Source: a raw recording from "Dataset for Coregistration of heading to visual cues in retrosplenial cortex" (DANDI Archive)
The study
The authors image calcium activity in mouse retrosplenial cortex, in local neurons or in incoming axons, and ask how this region relates the sense of heading to visual landmarks. An awake, head-fixed mouse walks in an air-floated circular chamber with wall cues; a motor turns the chamber, so heading relative to the cues changed while the head stays still.

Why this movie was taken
It is one of many recordings in the collection, not chosen for what it shows, and may be uneventful. Male mouse SKKS094 (Slc17a7-Cre); identical cues on opposite walls; lighting not recorded. The single grey panel shows GCaMP fluorescence (6s in the file, 7b in the paper; brighter when active) in virally labelled axons and boutons from the anterodorsal thalamic nucleus. The file's imaging-plane field says "soma recording", at odds with this. Pixels 1.09 µm, field about 414 µm. 180 frames, about 0.3 s apart (assuming 10 raw frames/s), 0 to 53.7 s. Chamber still until 3.8 s, then turning at about 19 degrees/s from 3.9 s; back at the starting heading at 23.3 and 42.1 s. Each frame averages 3 raw frames, binned 2x2 and lightly smoothed; fixed contrast; motion and bleaching uncorrected. This is an excerpt of a longer recording, and orientation may be rotated or mirrored.

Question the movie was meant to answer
Does fluorescence of individual structures change over the clip, and does any change relate to chamber movement or heading?

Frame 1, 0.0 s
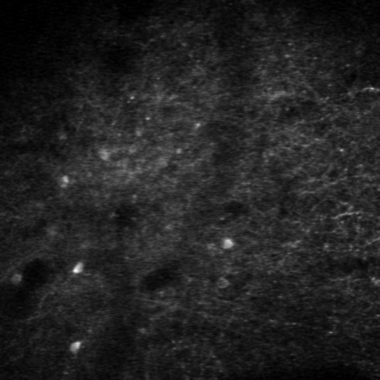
The thalamic axons filmed here carry head-direction signals into retrosplenial cortex. In other work, many anterodorsal thalamic neurons fire when the head points one way, driven by vestibular and self-motion input and anchored by visual landmarks. Spikes invading a bouton open calcium channels; calcium triggers glutamate release and brightens GCaMP, with a decay slower than the spikes. Because the head stays fixed while the chamber turns, vestibular rotation cues are largely absent, so the test is whether moving landmarks alone can shift activity among axons. Identical cues on opposite walls also make headings 180 degrees apart look alike.

The chamber is still, so this is a baseline view at one heading. Fine fibres and puncta form a dense neuropil mesh, with longer beaded processes along one side, as expected of axons with boutons. Several compact bodies roughly 10 µm across, one a ring around a dark centre like a nucleus excluding the indicator, look like cell bodies. That fits the file's "soma recording" better than axons alone; they may be local neurons labelled by viral spread, though swollen or autofluorescent structures are possible. Dark gaps are probably vessels or their shadows. One frame cannot separate high activity from high indicator expression.

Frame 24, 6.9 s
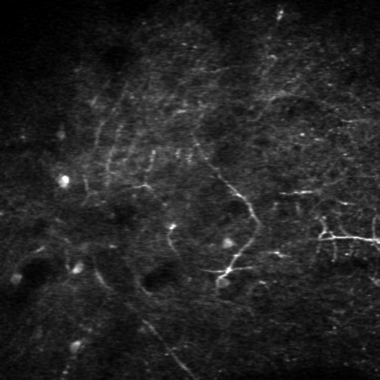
Different thalamic axons probably become active in turn. Before the chamber moved, a beaded axon at one edge more than doubled in brightness within the first 0.3 s, its separate boutons filling with calcium; it stays bright to about 4.2 s, is down to roughly half by 5.7 s and is faint by 6.9 s. A second beaded axon, below the central vessel gap, flashes from 3.6 s, peaks at 3.9 s and is nearly gone by 5.4 s. Both began before the turn, so rotation cannot have triggered them. From about 4.8 s, soon after turning began, a second set lit up across the field: a long smooth trunk, a trunk with short side branches, and several parallel fibres. Most remain bright at 6.9 s, about 57 degrees into the turn. Such widespread co-activation suggests branches of one arbor, or several cells sharing an input. Cell bodies and vessel gaps stay in place, arguing against a large focus shift.

One trunk reaches the ring-shaped body, so it could be a local neuron's dendrite, or an axon merely passing over it. The brightest cell body also roughly triples in signal. Timing fits a visual or heading response, but arousal or walking could do the same; later passes of this heading can test that.

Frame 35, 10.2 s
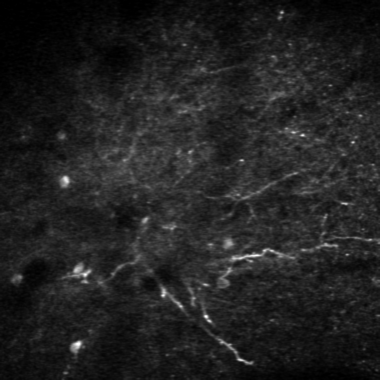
A new set of branches probably fills with calcium here while the earlier set's calcium clears. The long trunk and parallel fibres fade slowly on unchanged courses. From 9.0 s a bright branch beside the ring-shaped body, a diagonal pair below the central vessel gap and a process beside another cell body rise together, peak at about 10 s and already begin to decline. That fast rise and slow, shared decline is what firing followed by calcium clearance gives, and it suggests one arbor or several cells with a common input. A slanting fibre above, with onset near 9.3 s, joins them.

The vessel gap seems to split in two, but the dividing line is an extension of the diagonal process lying across the gap and brightening in step with it, so neither the vessel nor the focus need have changed. Cell bodies keep their places, and sideways movement stays below about 1 µm.

The thick, mostly smooth stretches suit local dendrites at least as well as thalamic axons. Onset comes about 95 to 100 degrees into the turn. Heading tuning would predict the same set at that heading on the next lap; a single event cannot show it.

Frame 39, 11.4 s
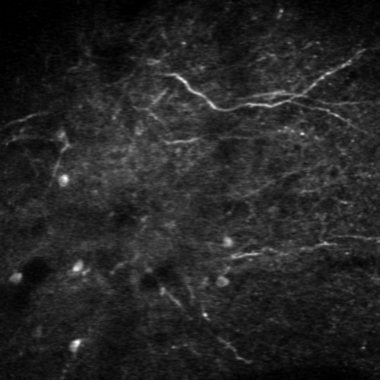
A new set of processes most likely fires here while the previous set's calcium decays. The diagonal pair near the vessel and the branch beside the ring-shaped body dim gradually in place, without changing course. A smooth, branching trunk, more than 200 µm long, is at most faintly hinted at 10.8 s but bright along its length by 11.1 s. Spikes spreading along one arbor could do that, whether axon or local dendrite; its few beads leave that open. Fibres beside a dim cell body at the far edge rise at the same moment, suggesting they belong to the same arbor or share its drive.

The diagonal process still crosses the vessel gap as it dims, and a row of bright boutons persists, so the plane has not obviously changed. Tissue movement of about 1 µm is too small to swap one arbor for another.

Onset falls roughly 130 to 135 degrees into the turn, about 2 s after the previous set. Heading tuning predicts recurrence at that heading; arousal or walking need not.

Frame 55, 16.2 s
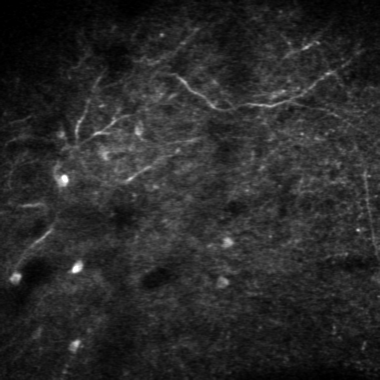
The long trunk probably fires a second burst here. It dims from 12.3 s, is down to well under half by 13.8 s, returns to its earlier brightness by 14.7 to 15.0 s and is weaker again by 16.2 s. Its two arms, its middle, a neighbouring fibre and the fibres beside the brightest cell body fall and rise in step, as branches of one arbor or cells with a shared input would. The course never changes, and the tissue was nearly still during the rise.

Other processes take a turn in between: near 12.9 s a short pair close to the field's centre and fibres at the far side brighten for about 2 s. The tissue does move at 15.3 to 15.9 s, when cell bodies shift together by about 3 µm, and that may soften the trunk's decay.

The trunk's bursts begin near 130 and 190 degrees of turn, so a single narrow heading preference, even one doubled by identical cues, does not readily explain them.

From 15.9 s another set emerges: branches converging near the brightest body, and a tapering process apparently reaching the body beside the large vessel gap. These look more like dendrites of local neurons than thalamic axons, though their identity is unproven.

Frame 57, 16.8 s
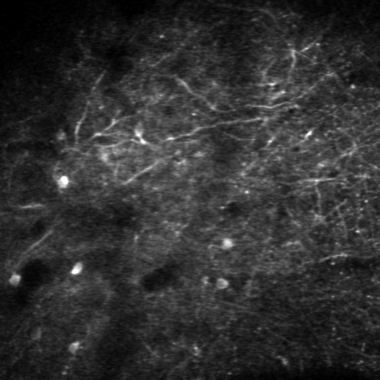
Two sets of processes probably fire in quick succession here, with some tissue movement on top. The branches converging near the brightest body and the tapering process peak at about 16.5 s and then fade on fixed courses. Between 16.5 and 16.8 s a straight process over 100 µm long, T-shaped branches, a forked process farther off and a dense field of puncta all brighten together. An onset within 0.3 s across the field suggests strong shared drive, or large arbors of a few cells. Cell bodies slide together by about 1 µm in this interval, the tail of a larger jolt just before it, so part of the apparent novelty could be a slightly different depth.

The long trunk keeps dimming at about the rate it did after its first burst, and all its parts lose signal together.

The straight process lines up with a short, bright stub on a small cell body, so it may be a local neuron's dendrite. The puncta fit thalamic boutons better, and some may truly be active.

The chamber is about 235 degrees into the turn. One onset cannot be read as heading tuning, but the shapes are distinctive enough to recognise if they return.

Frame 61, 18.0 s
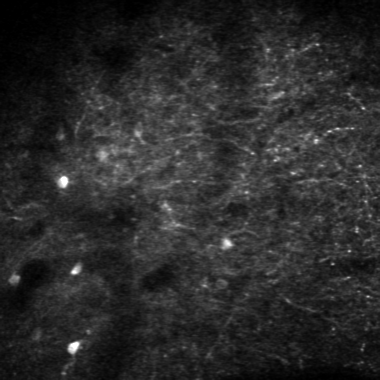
Calcium probably clears from the 16.8 s set while rows of boutons become active. The straight process, the T-shaped branches and the distant fork dim together on their own courses, each losing about half its signal by 17.7 s, as expected when firing stops. Rows of boutons emerge from 17.1 s and persist to 18.0 s, the best candidates here for thalamic axons. Boutons along one row light up together, as spikes travelling down an axon would make them. A star-like tuft near the field's centre also begins to fill.

Cell bodies barely move sideways. One dims toward a thin ring while another, with a process trailing from it, more than doubles. A slightly tilted or deeper plane could do both, but so could separate activity in the two cells; as the fibres decay so uniformly, a large change of depth is not needed.

The bouton row begins about 243 degrees into the turn. Its return near this heading on the next pass would be a useful test.

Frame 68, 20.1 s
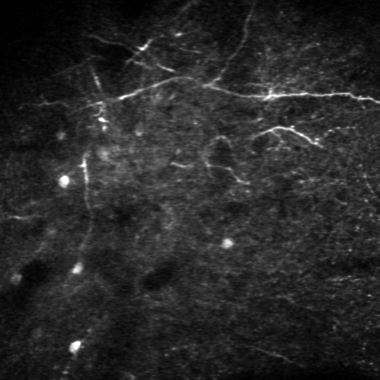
A large branching arbor probably fires here, filling with calcium within about a second. It is barely hinted at by 19.2 s, clear at 19.5 s and brighter at 19.8 s, when its side branches join in along fixed courses. The main trunk runs over 300 µm, and separate fibres and a loop around a dark gap light up nearly together, suggesting several branches of one cell or several cells sharing an input. The main vessel gaps and the row of boutons keep their places, favouring calcium entry over a new depth. Some slip is still likely, since the ring-shaped body fades out and other bodies slide about 2 µm.

A descending branch reaches toward a cell body, yet that body does not brighten. This weakens the idea that the branch is its dendrite; a passing axon is plausible, though few beads show.

Onset comes roughly 290 degrees into the turn. Recurrence near 38 s would support heading tuning; one event cannot.

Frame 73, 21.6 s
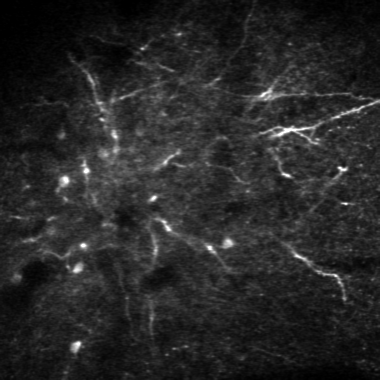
A second set of processes probably fires here while calcium in the 20.1 s arbor decays. The older trunk and the loop around the dark gap fade over about a second along unchanged courses. New branches are first clear at 21.0 s and bright by 21.3 s: one crosses the older curved branch, others fan out beside the central vessel gap, and a kinked fibre appears farther off. Both sets are visible together while most cell bodies and vessel gaps hold position, which favours calcium entry over a wholesale change of depth. The older trunk's middle fades more than its far arm, so some slip remains possible.

The near-simultaneous onset of separate branches suggests one arbor or shared drive. Their thick, mostly smooth stretches would suit dendrites of local neurons at least as well as bouton-bearing thalamic axons.

Onset falls roughly 315 degrees into the turn, about 30 degrees after the previous set. Successive heading preferences could produce that order, but recurrence near 39.8 s is needed to support it.

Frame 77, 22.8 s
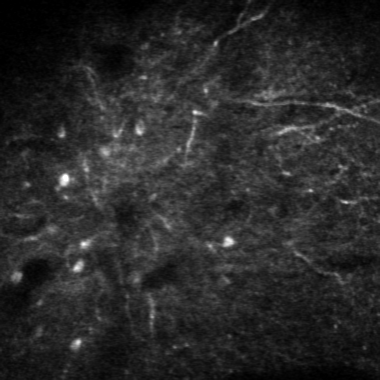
Calcium in the 21.6 s set probably decays here while two further sets light up. The branches beside the central vessel gap and the kinked fibre dim in place through 22.5 s, as expected when firing stops and calcium is cleared. A further set peaks at about 22.2 s: a pair of long, thin processes below the central gap, short stretches and bright spots around the brightest cell body, and thick processes leading toward the large gap. These probably cross or touch the cell body, giving it a lumpy outline.

At 22.8 s three more processes appear, all absent or at most faint 0.3 s earlier: a long, mostly smooth trunk crossing the older branch, a short process ending in a bright knob, and a fork farther off. They rise together, perhaps from a shared input.

Cell bodies jolt together by about 3 µm at 22.5 s and settle by 23 s. A depth slip may accompany this, since the ring-shaped body re-emerges, but each set keeps its own course across the jolt.

The onsets fall near 329 and 353 degrees. Successive heading preferences could produce such an order, but bouts of arousal or walking could pace it too. Recurrence on the next pass would help decide.

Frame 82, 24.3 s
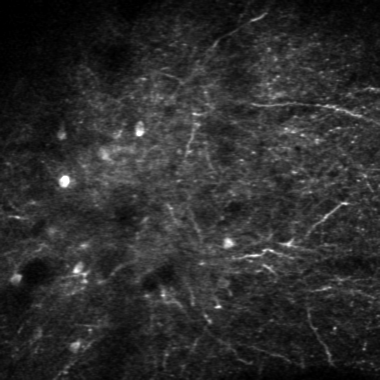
Calcium probably peaks and decays in the long trunk while a fourth set of processes becomes active in two steps. The trunk is brightest at 23.1 s and fades slowly along the same course, as expected while calcium is cleared. A kinked process beside the central cell body is faint at 23.4 s and bright by 23.7 s, together with the diagonal pair below the central gap and the process beside another cell body. These follow the same courses as the set that fired at 9 to 10 s, so the same processes have very probably fired again. The gap again looks divided, because the diagonal process crosses it.

At 24.3 s a star-shaped junction with a straight branch, and descending fibres, appear across the field within 0.3 s. They were not part of the earlier event, so at least some of them probably belong to other cells. The oval cell body brightens as well. Fine puncta also stand out more, perhaps thalamic boutons.

The chamber has just passed its starting heading. The returning set came near 95 degrees on the first lap and near 5 degrees now, which a fixed heading preference does not predict; arousal or walking could drive both.

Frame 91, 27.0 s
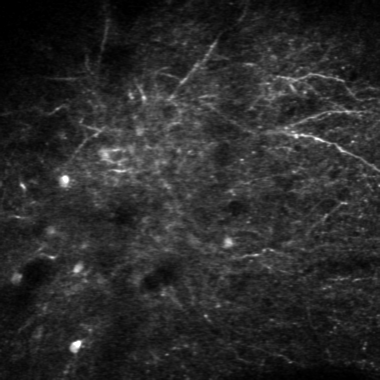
Calcium probably clears from the previous set of processes before another set fires abruptly across the field. The diagonal pair and the kinked process beside the central cell body gain signal again near 25.2 s, then fade along an unchanged course, while the star-shaped junction and descending fibres also dim.

Between 26.1 and 26.4 s, a forked trunk, a long diagonal process and branches around a cluster of cell bodies light up. The trunk and the diagonal rise in step, favouring one widespread arbor or shared drive. From 26.7 s a wavy branch above the fork joins them slightly later, so it probably belongs to another cell. The central gap and cell bodies hold position. Meanwhile the oval cell body fades and one far away doubles in brightness over about 2 s, which calcium in that neuron could explain, although a small depth change is possible.

Onset comes near 60 degrees of the second lap. No new set was noted at that heading on the first lap, which weighs against simple heading tuning. The 16.8 s change came roughly opposite, but the forked trunk took no part in it.

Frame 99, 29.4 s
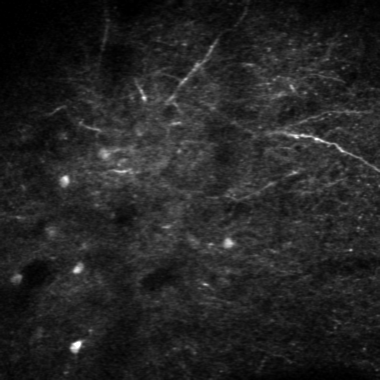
The forked trunk and the long diagonal process probably fire a second burst here. From 27.0 to 28.2 s both lose about half their signal at the pace of calcium clearance, and within 0.3 s, at 28.5 s, both jump back to full brightness or above on their old courses, joined by a curved side stretch at the diagonal's end. The two keep step throughout, which suggests branches of one arbor or a tightly shared input.

A brief tissue movement at 28.2 s softens edges and puncta for about one frame, so it may deepen the dip, but it cannot account for a dimming that began a second earlier. The wavy branch above the fork keeps fading through the trunk's return. As it lies in the same field and depth, this favours separate activity in different cells over a plane that left and came back.

A slanting process emerges near 28.8 to 29.1 s. It closely follows the slanting fibre that appeared at 9.3 s, and both onsets come near 100 to 107 degrees of their laps, the closest heading match so far. The trunk's own two bursts, near 60 and 100 degrees, count against narrow tuning there.

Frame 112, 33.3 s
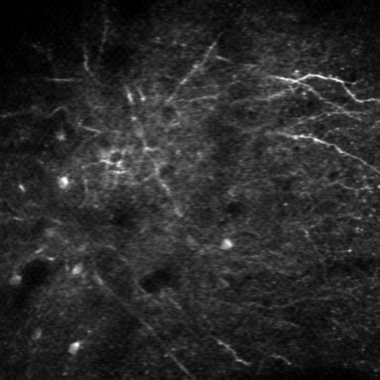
Repeated calcium bursts in several processes, not all in step, probably drive this interval. The forked trunk dims to 30.0 s and fires again at 30.3 s while the slanting process below it hardly changes, so they need not share a signal. The branching process above the trunk, the wavy branch that first lit near 27 s, is bright again by 31.2 s.

Both trunk and upper process then dim to 32.7 s and return on their old courses by 33.3 s, with fibres around a dark, cell-sized centre. Such a shared onset suggests common drive to different cells. The trunk has now fired four times at roughly 2 s intervals, each burst jumping up within about 0.3 s and decaying over a second or more.

From 33.3 s the diagonal pair below the central gap begins to brighten too, which again makes the gap look reshaped because one of them crosses it.

The trunk's bursts span about 60 to 190 degrees, arguing against narrow heading tuning. The upper process has fired near 67, 143 and 189 degrees. It stayed dark throughout the first lap, so the first-lap episodes near 130 and 190 degrees were a different trunk.

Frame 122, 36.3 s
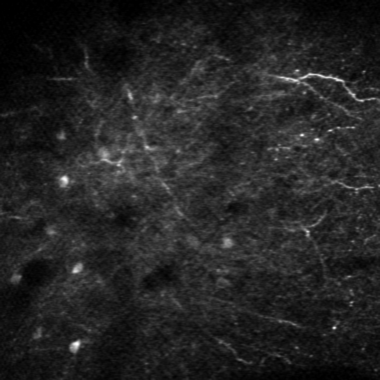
A set seen on the first lap probably fires again here, and a row of likely thalamic boutons then stands out. From 33.3 s the diagonal pair beside the central vessel gap brightens, peaks near 34 s and decays over about 2 s, with weaker signal in the branch beside the central cell body. These are the processes that fired at 9 and 24 s. The upper process and the central slanting fibre dim together to 34.5 s and burst again by 35.1 s on their old courses, so each group follows its own time course, as separate cells would.

The forked trunk does not fire again. By 34.8 s a beaded row lies near its position on a different course and stays bright to 36.3 s. It is the row that lit near 17 to 18 s, and its boutons probably fill with calcium as their axon fires.

The diagonal set has now begun near 95, 5 and 194 degrees, which no single heading preference explains. The bouton row began near 243 degrees on the first lap and near 221 degrees now, a closer match. By 36.3 s, near 249 degrees, a branched junction and a straight process emerge, but the straight process and T-shaped branches of 16.8 s stay dark, so that event is not repeating.

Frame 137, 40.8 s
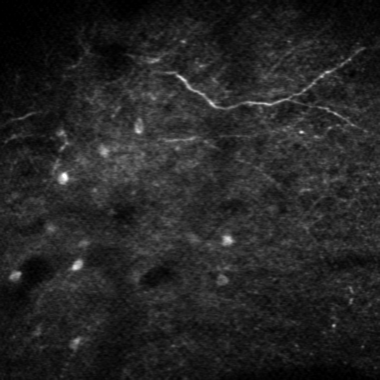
Slow calcium decay probably ends one set's activity, a brief burst interrupts it, and then the long trunk of the first lap fires again. The upper forked process dims along a fixed course. At 37.5 to 37.8 s the pair of thin processes below the central gap, and spots and short stretches around the brightest cell body, flash and fade over about 2 s. This is the set that fired at 22 s; it gives the cell body its lumpy outline. The branched junction has its own rebound at 38.4 s.

The trunk begins to brighten at 39.3 s and by 39.9 s is bright for over 200 µm, with its neighbouring fibre and those beside the brightest body. Its course is the one that fired at 11 and 14 s, so the same arbor, local dendrite or axon, has very probably been active again. Cell bodies slide about 2 µm at 40.8 s, after the rise, and the oval and ring-shaped bodies become clearer then.

No large arbor fired near 38 s, as a heading preference in the 20.1 s event would have predicted. The trunk began near 130 and 190 degrees on the first lap and near 310 now, so narrow tuning is unlikely. One bouton stays bright throughout, arguing against sharp tuning there.

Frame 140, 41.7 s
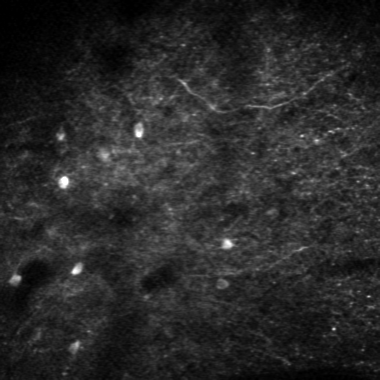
The trunk's calcium probably decays here while several cell bodies and likely thalamic boutons brighten during a jolt of the tissue. The trunk's arms, middle and neighbouring fibre lose signal together at the rate seen after earlier bursts, so clearance explains most of its fading. Cell bodies across the field shift together by nearly 4 µm between 40.8 and 41.7 s, and a small change of depth probably comes with that.

The oval body, dim since about 28 s, brightens several-fold, and the brightest body and the one beside the large vessel gap gain too. The jolts at 15 and 22.5 s were also accompanied by brightening of these bodies. A moved plane could do this, but so could neurons responding to the walking or posture change that moved the brain.

Puncta emerge from 41.1 s and are dense along one side by 41.7 s, including the bouton row seen at 17 and 35 s. Some boutons may be firing, but a depth change would help reveal them together.

A long process near the lower ring-shaped body becomes clear at 41.7 s, near 354 degrees. It is not one of those that lit at 22.8 s near this heading; that trunk stays dark.

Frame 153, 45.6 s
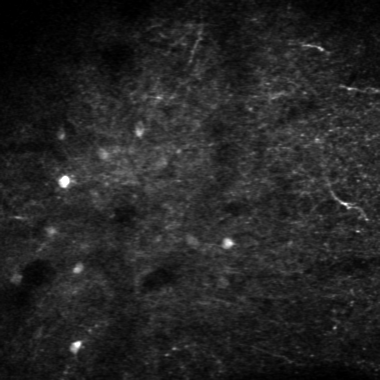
Calcium probably clears from the earlier trunk while short bursts fill other processes in turn. The trunk and the process near the lower ring-shaped body are almost gone by 43.8 s, fading on unchanged courses. A star-like tuft near the field's centre appears at 42.0 s, peaks at 42.3 s and fades over about 2 s. It has the shape of the tuft that lit near 18 s, so the same branches have probably fired again, near 355 degrees now and about 250 degrees before. A long straight fibre and parallel fibres stand out at 43.8 s and mostly fade by 44.4 s. So brief an appearance could be a small burst, or partly a depth slip.

From 45.3 s, a kinked branch and several separate segments light up far apart. Cell bodies and vessel gaps barely move, favouring shared spiking drive, although the segments' abrupt ends suggest a plane cutting obliquely through them. These smooth stretches cannot be assigned to thalamic axons.

This onset, near 65 degrees of the third lap, overlaps the 60-degree onset of the second. But the forked trunk that fired then stays dark, which argues against recurrence of one heading-tuned set.

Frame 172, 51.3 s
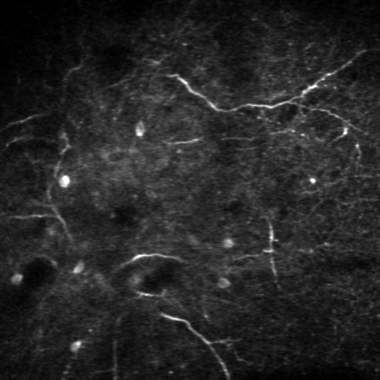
Two arbors of the first lap probably fire again here, in the same order. The kinked branch fades in place by 48.6 s, as expected while calcium is cleared, and a long straight fibre brightens briefly near 47.7 s. At 48.0 s the diagonal pair below the central gap, the branch beside the central cell body and the process beside another body rise together, peak at 48.9 s and decay over about 2 s. They follow the courses seen at 9 to 10 s almost exactly, even crossing the gap as before.

By 51.3 s a much larger network appears, absent at 50.4 s. It includes the long trunk that fired at 11, 14 and 39 s, still over 200 µm long, together with new members: curved processes hugging both sides of the central gap, a short vertical branch, a small bright body and a lower trunk. The tissue is nearly still during the rise, so shared spiking drive is likelier than a new depth.

The diagonal set begins near 115 degrees and the trunk near 165; on the first lap they began near 95 and 130. That echo is real, but the same processes also fired near 5 and 194 degrees, and near 309, on the second lap. Heading alone therefore does not explain them.

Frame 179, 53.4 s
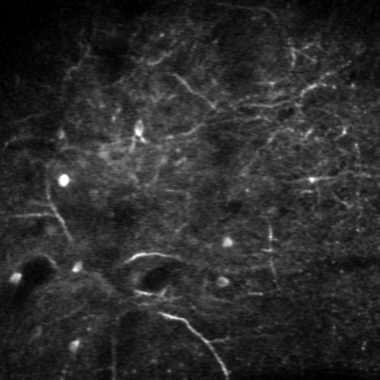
Calcium probably clears from the forked trunk while other processes fill in turn. The trunk stays bright to 52.2 s, then dims along its course, whereas the lower trunk and the curved processes beside the central gap stay bright. Cell bodies jolt together by about 3 to 4 µm between 52.2 and 52.8 s, so some slip is likely, but the steady brightness of the other set favours separate activity over a wholesale depth change.

From 52.2 to 52.8 s, a thin fibre extends from below the gap and a process descends from the oval cell body. By 53.4 s that body shows two short processes, the strongest evidence yet for local neurons with dendrites in view. The same cell carried a bright stub at 16.8 s.

The small bright body that lit at 51 s is about 7 µm across, large for a bouton, and by 53.4 s a fibre runs through it. It may be a dendrite seen end-on, or a small cell body. A star-shaped junction, a forked process and the long process beside the oval body also appear by 53.4 s, on the courses seen at 16.8 s.

That return begins near 215 degrees; the first came near 235. It is the closest match of a whole set, though nothing like it fired on the second lap.

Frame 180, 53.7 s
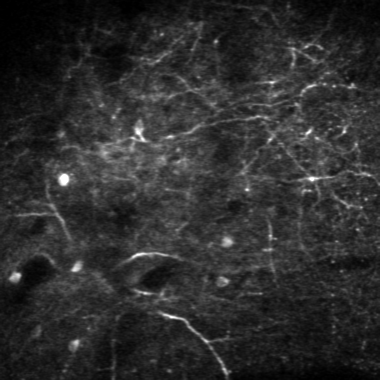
The set that fired at 16.8 s probably keeps filling with calcium as the clip ends. Within 0.3 s the long process beside the oval cell body, the star-shaped junction, the distant fork and short bright stubs gain further signal on fixed courses, and puncta nearby stand out. A shared burst would do this; a slight change of depth may add to it after the jolt 1 s earlier. The forked trunk's upper arm continues to dim as its calcium clears. A beaded row, a good candidate for a thalamic axon, gains distinct boutons. The central gap, its curved processes and the lower trunk hardly change, so any slip is small or uneven.

The small bright body now has processes leaving in about four directions. A small cell body, or a dendrite rising through the plane and branching, is likelier than an axonal varicosity, though crossing fibres could mimic one.

The chamber is near 220 degrees of the third lap. Individual structures clearly changed, and several sets demonstrably fired more than once. Most did so at different headings, and the few that matched did so on only two of three laps, so heading tuning remains unproven.

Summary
Thalamic head-direction axons would signal heading by filling their boutons with calcium when they fire. A few beaded axons do this here: one was bright with the chamber still (0 to 4.5 s), another flashed at 3.9 s, and a bouton row lit near 17, 35 and 42 s. Most of the activity, however, is in smooth, branching processes up to 300 µm long that resemble dendrites of local neurons. Each set rises within 0.3 to 1 s and decays over about 1 to 3 s on a fixed course, all its branches together, as calcium entry and clearance would produce.

Several sets fire more than once. The diagonal set below the central gap fires at 9, 23 to 25, 33 and 48 s, the long trunk at 11, 14, 39 and 51 s, and the forked trunk four times between 26 and 33 s, about 2 s apart. The set of 16.8 s returns at 53.4 s. The central gap seems to split only because an active process crosses it. The tissue does jolt by 2 to 4 µm near 15.3, 22.5, 41 and 52.8 s, when several cell bodies also brighten, so some depth change is likely then.

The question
Partly. Fluorescence of individual structures clearly changes. A link to chamber movement is not established: a large set fired about 1 s after turning began, but two axons brightened before it and the still baseline lasts only 3.8 s.

Heading does not explain most repeats. The diagonal set begins near 95, 5, 194 and 115 degrees, the long trunk near 130, 190, 310 and 165, and the forked trunk near 60, 100, 137 and 189. The better matches are the 16.8 and 53.4 s set (about 235 and 215 degrees) and a slanting fibre (100 and 107 degrees), each on two of three laps. The bouton row began near 243, 221 and then 348 degrees. Broad or conjunctive tuning remains possible. Three incomplete laps without walking data cannot separate it from arousal or chance.

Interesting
1. The smooth trunks may be apical tufts of local excitatory neurons. In visual cortex, layer 5 tufts show calcium events shared across nearly all branches (PMC6974354), as these do. Another recording from this mouse, also listed as axonal, contains similar cell bodies and smooth branches. I am fairly confident that dendrites are present, less so of why they are labelled. A depth stack, histology and a check of the session's metadata would test this.

2. On the first and third laps the diagonal set fired first, the long trunk 2 to 3 s later, and the 16.8 s set after that. The order broke down on the second lap. It could reflect heading, a repeated behaviour or coincidence; many laps with running and pupil records would tell.

3. Curved processes border the central vessel gap at 51.3 to 53.7 s, rising together with the long trunk. They may be dendrites deflected around a vessel, or labelled perivascular cells. I am confident of their position but not their identity; a vessel dye and cell-type staining would tell.

